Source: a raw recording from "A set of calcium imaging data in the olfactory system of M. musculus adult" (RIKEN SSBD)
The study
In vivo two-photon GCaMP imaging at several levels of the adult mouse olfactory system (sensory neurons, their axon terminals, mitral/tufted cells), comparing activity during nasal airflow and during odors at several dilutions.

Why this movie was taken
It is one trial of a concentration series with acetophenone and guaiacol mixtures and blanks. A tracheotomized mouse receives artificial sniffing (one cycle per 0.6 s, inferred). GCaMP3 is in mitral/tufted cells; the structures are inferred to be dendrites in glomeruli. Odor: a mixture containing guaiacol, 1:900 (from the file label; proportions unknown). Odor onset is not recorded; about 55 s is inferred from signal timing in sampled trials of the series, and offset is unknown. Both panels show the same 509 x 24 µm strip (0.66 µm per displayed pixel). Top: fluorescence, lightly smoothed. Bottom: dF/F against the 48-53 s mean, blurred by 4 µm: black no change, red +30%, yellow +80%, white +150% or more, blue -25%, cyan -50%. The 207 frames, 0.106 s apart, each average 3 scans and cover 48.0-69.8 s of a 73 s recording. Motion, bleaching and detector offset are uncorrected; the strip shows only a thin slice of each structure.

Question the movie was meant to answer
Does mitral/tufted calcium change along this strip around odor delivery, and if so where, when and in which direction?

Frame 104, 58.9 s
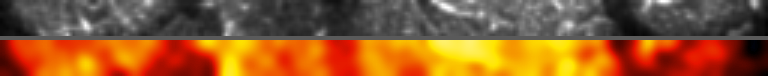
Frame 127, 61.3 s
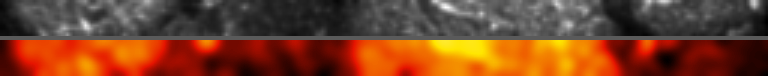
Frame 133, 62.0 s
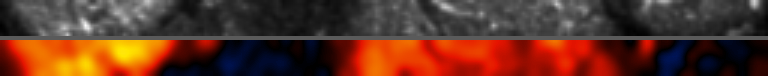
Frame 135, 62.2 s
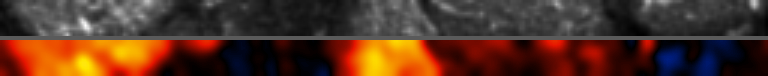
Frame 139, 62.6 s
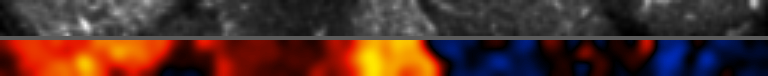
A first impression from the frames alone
One glomerulus falls silent during odor and reignites about 1 s after its probable end. The tufts reach the +150% display ceiling, then decline over successive sniffs to baseline by about 62 s, while central tufts still fire on every sniff up to 61.5 s. They dip to about -5% at 62.5 s, then jump to +12% and +40% in consecutive frames across the whole territory, and raw fluorescence brightens too. The earlier notes record a similar reawakening after the 1:2700 guaiacol mixture and the acetophenone mixtures (much later after 1:100), but not without odor. Possible causes are recovery of sensory neurons driven into strong adaptation or depolarization block as odor clears, release from presynaptic GABAergic inhibition, or rebound of the tufts themselves. The whole-territory synchrony favours a shared input or a glomerulus-wide event. Off-responses are known in olfactory systems; what stands out here is the full loss of the signal during odor followed by large recovery.

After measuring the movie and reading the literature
Glomerulus fades in strong odor, refires during washout
In one mouse, one smell-processing unit faded over successive sniffs of odor and then fired strongly again within about a second of the odor clearing in three of four odor trials, and only weakly and about eight seconds later in the fourth; the cause was not tested.

The cause is untested: no sensory axons, glutamate, odor trace or repeats come with these files.

What is seen is clear. In one dim territory, mitral/tufted tufts answer the guaiacol mixture strongly, then lose ground sniff by sniff until they reach baseline at about 61.8 s. In frames 138-141 the whole territory goes from -15 to +117%, about four times the largest pre-odor two-frame change. Neighbours and the dark gap do not jump and the image does not shift. This starts a growing, sniff-locked train that lasts to the end of the movie. Strong return occurs in 3 of 4 odor trials, weak late return in 1 of 4, none in the single blank.

The reader's wording needs narrowing. Here the territory still responds at 61.0 s, so its silence is brief and begins about when the central patch switches off. Silence well inside the odor period is seen in 2 of 4 trials, and Gua2700 never reaches baseline. With acetophenone 1:300 a neighbouring territory also falls and returns.

Overdriven sensory input that recovers as the odor thins remains the best guess. Faster fading at the stronger dose in both pairs supports it: 2.22 against 2.75 s, and 3.17 against 5.93 s from onset. Three results weaken it. Return comes 0.74, 0.85 and 0.95 s after the central patch switches off in three trials, with no dose grading, while acetophenone 1:100 takes about 7.9 s; a release from inhibition at odor end would also give similar delays. Airflow modulation is lost in other patches too. And the dip below baseline exceeds the blank's own -21% in only 1 of 4 trials.

Processing: the frames average 3 scans, and the excerpt ends at 69.8 s, so averaging can hide events under 0.1 s and the cut hides how the acetophenone 1:100 return develops. The baseline choice and unsubtracted offset affect percentages and small negative values. Neither these nor the thin strip would readily create a local, sniff-locked jump that also appears in the gray panel; a thin strip does prevent saying that the whole glomerulus took part.

Of the papers opened, PMC8059884 is nearest: it reports concentration-dependent adaptation and loss of inhalation coupling in glutamate input. Post-odor refiring is what is left, but Lecoq 2009 could not be opened and the probable source paper was not found; its Fig 6/S6 may show these traces. I score this as a new case of a known kind.

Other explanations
1. Presynaptic GABA-B or other inhibition lifted at odor end, about 22%. For: the return follows odor end at a similar 0.74-0.95 s in 3 of 4 trials; whole-territory synchrony. Against: Acp100 stays silent for over 6 s after the central patch is off, though the left patch remains active then, so lateral inhibition is not excluded.
2. Tuft rebound or depolarization block in mitral/tufted cells, about 10%. For: tufts share a glomerulus. Against: a growing sniff-locked train over 7 s; block would be expected to leave calcium raised, yet it is near baseline.
3. Second odor pulse, about 4%. Against: central and right patches do not rise; blank transients lie at 55.3 and 61.3 s. No odor trace, so not fully excluded.
4. Ordinary off-response to the switch, about 3%. Against: lasts to the end of the movie; absent in the blank, whose flow-switch-like transients appear in other patches.
5. Motion, focus or display, about 1%.

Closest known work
Nearest paper opened: PMC8059884 (passages read). Glutamate onto mouse mitral/tufted dendrites at 3 concentrations. Same: more adaptation and less inhalation coupling at the highest concentration; odorant-dependent clearance suggested. Left as new: strong sniff-locked refiring after odor in a faded glomerulus, not described in the passages read.

PMC6666444 (Lecoq, Tiret, Charpak 2009): tried, not available. Known only through citing papers: peripheral adaptation at high odor concentration. Likely the same fading; whether refiring is shown could not be checked.

PMC8474650 (passages read): adaptation arising within the bulb; supports the inhibition rival.
PMC11908152 (passages read): non-monotonic glomeruli with rising concentration, attributed to bulb processing and not to rapid adaptation.
PMC3578271 (passages read): transient off-responses in single juxtaglomerular cells, a different cell type.
PMC5890244 (passages read): first sniff only; no match.

Depolarization block in sensory neurons is recalled from memory; searches 13, 17, 18, 22 returned no direct paper.

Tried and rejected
Image shift (at most 0.1 px in the central patch); spill from neighbours (gap and adjacent strip flat); duplicate or saturated frames; one display path or region choice (present in the dF/F panel and with shifted regions); occurrence without odor.

Claims of mine dropped after a check: dose-graded return delay; loss of airflow modulation as evidence specific to this glomerulus; a below-baseline fall as a general feature. Also dropped: strict 'one glomerulus' wording.

